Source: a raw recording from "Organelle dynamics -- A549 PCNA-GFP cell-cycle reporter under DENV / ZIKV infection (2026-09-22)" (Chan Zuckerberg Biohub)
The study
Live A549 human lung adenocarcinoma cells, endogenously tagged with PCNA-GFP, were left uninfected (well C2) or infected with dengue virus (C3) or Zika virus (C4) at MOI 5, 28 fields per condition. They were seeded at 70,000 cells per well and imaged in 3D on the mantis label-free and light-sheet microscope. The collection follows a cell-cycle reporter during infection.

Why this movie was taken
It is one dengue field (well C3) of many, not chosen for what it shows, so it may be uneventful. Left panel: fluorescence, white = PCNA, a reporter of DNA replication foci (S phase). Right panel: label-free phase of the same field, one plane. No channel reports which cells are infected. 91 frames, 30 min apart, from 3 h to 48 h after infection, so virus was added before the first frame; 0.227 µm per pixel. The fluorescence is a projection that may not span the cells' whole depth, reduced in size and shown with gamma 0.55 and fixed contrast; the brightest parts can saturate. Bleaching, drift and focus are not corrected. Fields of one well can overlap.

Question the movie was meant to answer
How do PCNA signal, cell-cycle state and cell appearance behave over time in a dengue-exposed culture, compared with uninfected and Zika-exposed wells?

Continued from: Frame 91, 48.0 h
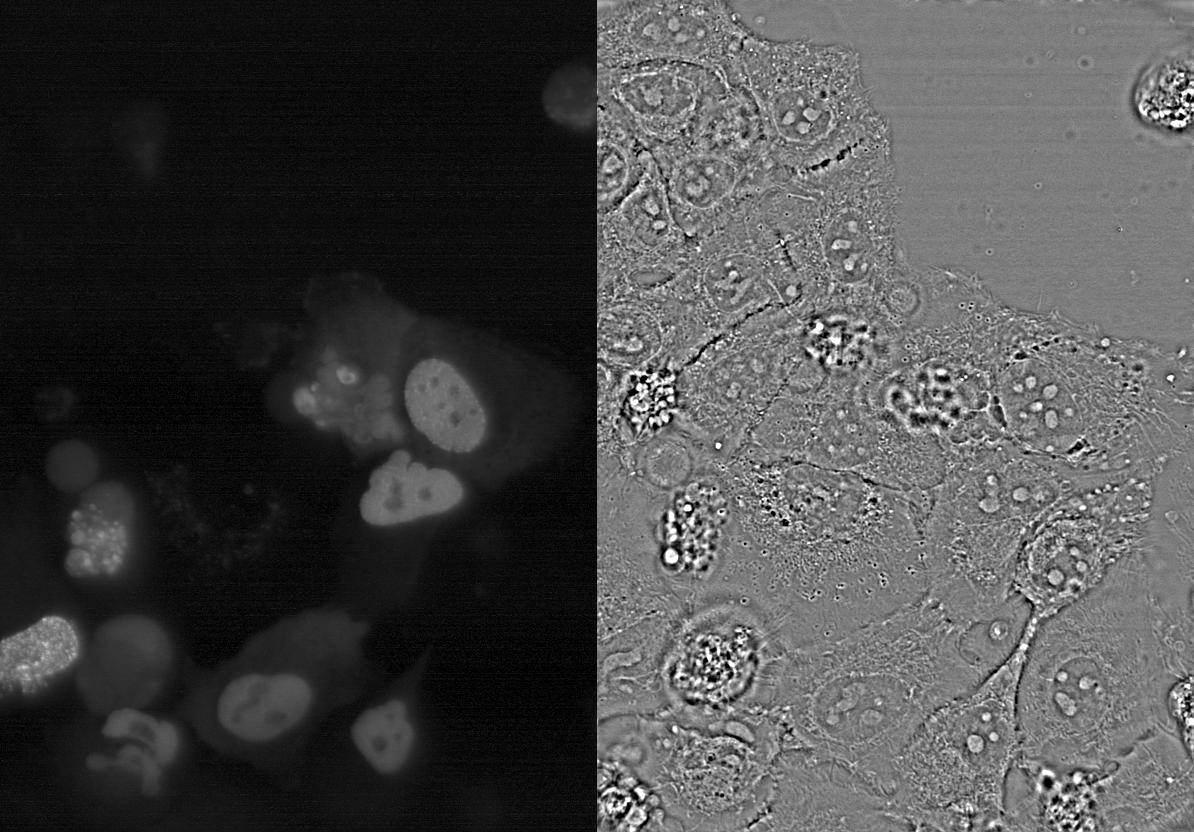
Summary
These A549 cells report their cycle through PCNA: the clamp gathers into replication foci in S phase, is diffuse in G1 and G2, and fills the cell when the nuclear envelope breaks down. From 3 to about 22 h the culture cycles asynchronously. Foci go from fine to coarse and then vanish as clamps unload, as at 8 to 9.5 h. Three followed cells then divide within about 1 to 2 h of S-phase exit, near 12, 16 and 21.5 h, close to the G2 of about 2 h measured in HeLa cells [PMC3447815]. Daughters rebuild nuclei and re-import PCNA, but their G1 varies widely: about 4 to 5 h in two sisters, 9 to 9.5 h in two other lineages, 15 to 16 h in two more, and no S phase within 45 h in one cell.

Death appears from about 16 h: two PCNA-positive cells fragment by 18 to 19.5 h, each about 6 h after entering S, and PCNA-dim cells follow from 26.5 h. S lasts about 13 and 16 h in two cells followed throughout, and about 22 h in another. Division continues to about 45 h, so cycling and death coexist.

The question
This movie answers the question partly. Within this dengue-exposed field, S phase, mitosis and G1 re-entry all occur, so exposure did not impose a general arrest (3 to 22 h; late mitosis at 37.5 to 38 h; S entry at 38 h). Cell appearance worsens in some cells, with blebbing, collapse and droplets (16 to 19.5, 26.5, 34 and 42.5 h). It cannot link these changes to dengue: infected cells are unmarked and few cells are PCNA-bright. Three uninfected fields of the same experiment show the same kinds of irregularity, including a nucleus that left S near 15 h and never divided, nuclei diffuse for more than 30 h, and PCNA-filled fragments among living cells. A Zika field holds many rounded, refractile bodies by 42 to 48 h. These few fields were not scored, so they show only that the cycle anomalies are not specific to dengue. Light stress, crowding and cell-to-cell variation remain alternatives.

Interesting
First, two right-hand sisters, born at 12.5 h, entered S after only 4 to 5 h, lost most foci 5 to 6 h later, then became focal again by 33.5 h without dividing. One died by 34 h; the other unloaded by 41.5 h and showed faint foci once more from 46 h, still undivided. Stalled and resumed replication after premature S entry is a candidate; re-replication or repair could also explain it. The first recurrence is fairly certain, the third episode is weak, and the mechanism is unknown. EdU pulses, DNA content, geminin/Cdt1 reporters and γH2AX would distinguish them.

Second, sister cells diverged in three pairs. Of those born near 3 h, one replicated from 18 h and divided at 37.5 h while the other stayed diffuse to 48 h. One 16.5 h daughter entered S at 26 h while the other stayed unreplicated and increasingly folded. One 22 h daughter entered S at 38 h and the other had not by 48 h. In other cells, DNA damage from the mother's S phase can arrest daughters through p21 [PMC5364389]; missegregation is another possibility. Confidence is high for the divergence, low for the cause. Track many sister pairs in all wells with p21, 53BP1 and DNA reporters, then stain for viral antigen.

Third, PCNA-filled apoptotic fragments stayed against or over a living neighbour from about 35.5 to 48 h, possibly engulfed. Confidence is low because the projection hides depth. Membrane and lysosomal labels with 3D imaging could test uptake, and viral antigen staining whether it transfers virus.

